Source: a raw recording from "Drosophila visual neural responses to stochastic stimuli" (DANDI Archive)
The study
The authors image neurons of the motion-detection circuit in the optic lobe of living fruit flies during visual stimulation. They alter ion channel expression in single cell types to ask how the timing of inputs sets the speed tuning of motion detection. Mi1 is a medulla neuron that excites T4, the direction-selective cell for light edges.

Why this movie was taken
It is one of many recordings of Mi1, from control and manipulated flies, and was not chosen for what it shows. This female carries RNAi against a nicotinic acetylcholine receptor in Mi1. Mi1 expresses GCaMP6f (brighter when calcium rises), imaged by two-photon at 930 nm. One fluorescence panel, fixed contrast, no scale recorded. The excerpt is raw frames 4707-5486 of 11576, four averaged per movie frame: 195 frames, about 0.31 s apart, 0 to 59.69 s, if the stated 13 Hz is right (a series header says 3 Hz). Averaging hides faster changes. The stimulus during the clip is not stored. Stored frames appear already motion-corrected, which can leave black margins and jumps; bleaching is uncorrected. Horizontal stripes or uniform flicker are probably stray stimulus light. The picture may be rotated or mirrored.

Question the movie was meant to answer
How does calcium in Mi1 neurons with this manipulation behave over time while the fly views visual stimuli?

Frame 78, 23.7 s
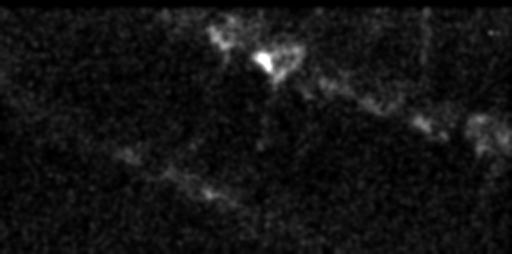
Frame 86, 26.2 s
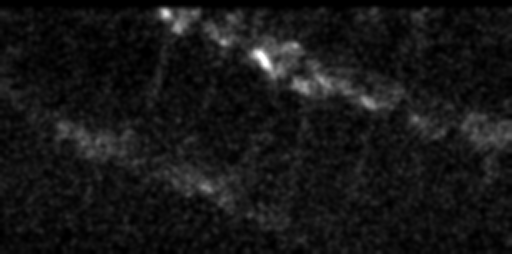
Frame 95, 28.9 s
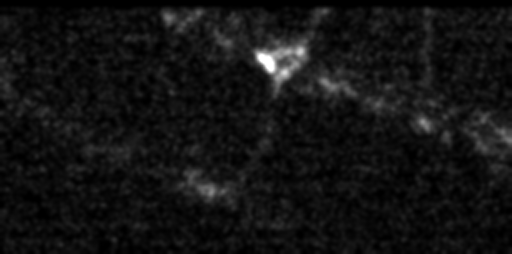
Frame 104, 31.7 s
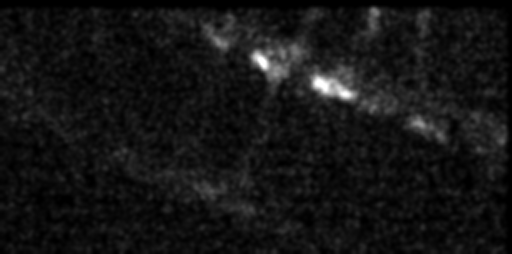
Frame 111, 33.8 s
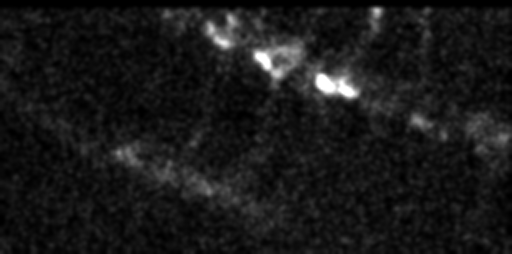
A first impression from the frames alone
One whole Mi1 cell stays strongly elevated for about 8 s and outlasts the stimulus epoch by about 3 s. Seen: varicosity, loop and second-band cluster rise three- to fourfold together at 23.4 s. They stay bright to 31.4 s, although flicker gives way to steady stripes from 28.3 s and neighbouring columns fade. The loop keeps its outline and the same parts were dim at the same focus at 20-23 s. Established: GCaMP6f should decay within about a second of the drive ending, and Mi1 usually follows luminance rather than holding it. Inference: drive or intrinsic depolarization persists in one cell, for example as a plateau, slow calcium removal, spontaneous network drive, or a bright steady pixel at that point of the screen. Whether this relates to the receptor knockdown cannot be told from this clip.

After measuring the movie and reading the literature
One fly vision cell stays switched on alone
In a fly's visual system, one whole neuron lit up about fourfold for over eight seconds and stayed bright for three to four seconds after the flickering light stopped, while most neighbours were near their resting level.

Mi1 carries brightness increases to the motion detector T4. What cannot be tested comes first: no stimulus log, gaze, darkness or voltage record exists for this clip, so the cause of what follows is open.

What is seen is firm. One cell brightens within a single movie frame at 23.4 s, just after a stimulus epoch starts. Its varicosity, loop, axon, upper neurite and lower terminal are 3- to 5-fold brighter at 28-31 s than at 20-23 s, and a difference image draws one whole cell. It stayed in focus while dim, and drift was shared with distant regions. Averaging four frames, motion correction and display clipping could not create this; unclipped pixels alone rise 3.8-fold.

Stray light shows 5 s of flicker alternating with 5 s of steady light. Flicker ended near 28.2 s, yet the cell stayed above half until +4.7 s. Across eight columns, 1 of 11 qualifying epoch ends held for over 3 s; the other ten fell within 1.8 s. The same cell fell within 1.2 s at its other four ends, from lower levels. So slow indicator or calcium removal is unlikely as a fixed property. Mean steady light was alike throughout, but the cell was high in one interval.

It has company. The next column rose near 31 s in steady light, and in knockdown fly 3420 two columns switched on near 57 s. Isolated whole-cell events thus appear in 2 of 6 movies.

Evidence against a wider claim is substantial. Control 2782 fails to fall after flicker at 19 of 73 ROI-ends, more often than any knockdown fly (4/22, 4/22, 6/40), while the other control and the Shaker fly give 0/84 and 0/55. The twofold test favours knockdown flies (2 of 3 versus 0 of 3), but other measures overlap. I drop the knockdown link as unsupported.

My reading, at about 50%, is drive that does not come from the screen, circuit or intrinsic. The main rival, about 33%, is local light or an eye movement: Mi1 holds a plateau in steady light (PMC6845231), fly retinas move spontaneously (PMC10103069), and columns brightened in neighbouring order.

The source paper could not be opened and its abstract does not mention this. The nearest opened paper, PMC6845231, reports light-driven averaged plateaus; a single cell holding after the flicker is what remains, and I did not find it in print. The deciding test is alignment of all raw frames to the stimulus log, then recording in darkness.

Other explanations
1. Steady local brightness, or eye movement placing a bright edge on this column: about 0.33. For: Mi1 holds a calcium plateau during 5 s of light (PMC6845231); retinas move spontaneously and shift receptive fields (PMC10103069); columns brightened near 23, 31 and 39 s in neighbouring order (three events, noticed afterwards). Against: mean background level, and the cell low in two other steady intervals. Not excluded.
2. Slow calcium removal or indicator kinetics as a fixed property: about 0.03. Against: same cell falls in 0.1-1.2 s at four other epoch ends, though all from lower starting levels (166 here versus 76-124). A slowing that appears only at high calcium load is not excluded, but the flat trace argues against it.
3. Focus, motion, averaging or display artefact: about 0.04. Averaging four frames (0.31 s) cannot make an 8 s event; the stored motion correction cannot raise one cell and its axon 3- to 5-fold while neighbours stay at 0.91-1.68. Display clipping flattens the top. The 60 s excerpt limits how unusual it can be called.
4. Local damage or calcium overload: about 0.10. Against: the cell recovers and responds later.

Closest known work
Nearest opened: PMC6845231 (passages read). GCaMP6f in Mi1; a 5 s full-field ON step gives a transient then a plateau within 2 s. Same: seconds-long high Mi1 calcium. Differs: light-driven and averaged, keeping only ROIs positively correlated with the stimulus. Left as new: one cell holding high after mean-light flicker ended, with neighbours low.
PMC13211874 (passages read): Mi1 transient and plateau to flashes; C2 feedback sharpens timing and lowers gain. Differs: no single-cell persistence in the passages read.
PMC10103069 (passages read): spontaneous retinal movements shift receptive fields and activate visual neurons. Same: a route to activity in a static scene. Differs: not Mi1, no 8 s single-column event.
PMC6079023 (search opening only, not opened): L1 activation lowers Mi1 calcium. Differs: no persistence described.
Searches returned no report of persistent or spontaneous adult Mi1 activity; one last search was refused because the allowance was spent.

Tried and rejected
Genotype link: not supported. The hold test gives 19/73 in control 2782. The same movie has an isolated structure (378,239), at the edge of a diffuse bright body, up for about 14 s twice. A share-of-ON-amplitude test gave steady-light levels above 0.6 in 5 (main), 20, 28 (knockdowns), 0, 6 (controls) and 12 (Shaker-DN) ROI-epochs, so it does not separate genotypes. Slow steady-light variability overlaps (0.51, 0.39, 0.31 knockdown; 0.12, 0.17 control; 0.35 Shaker-DN). Variance explained by epoch overlaps (control 2782 0.03, knockdowns 0.12, 0.02, 0.01).
Counting elevations that begin in steady light (main 5, 3420 15, 2478 9, controls 20 and 1, Shaker-DN 18) is unusable: many in control 2284 start within 0.4 s of stimulus onset, an epoch-edge effect, and main's fall at 31.4-32.9 s. At least one Shaker-DN ROI (229,32) does start mid-steady-period. Knockdown 2478 fails the twofold test. The other four ends of the lead cell started lower.
Also rejected: fixed slow clearance, focus and shift, repeated frames, clipping. A march across columns is not claimed.

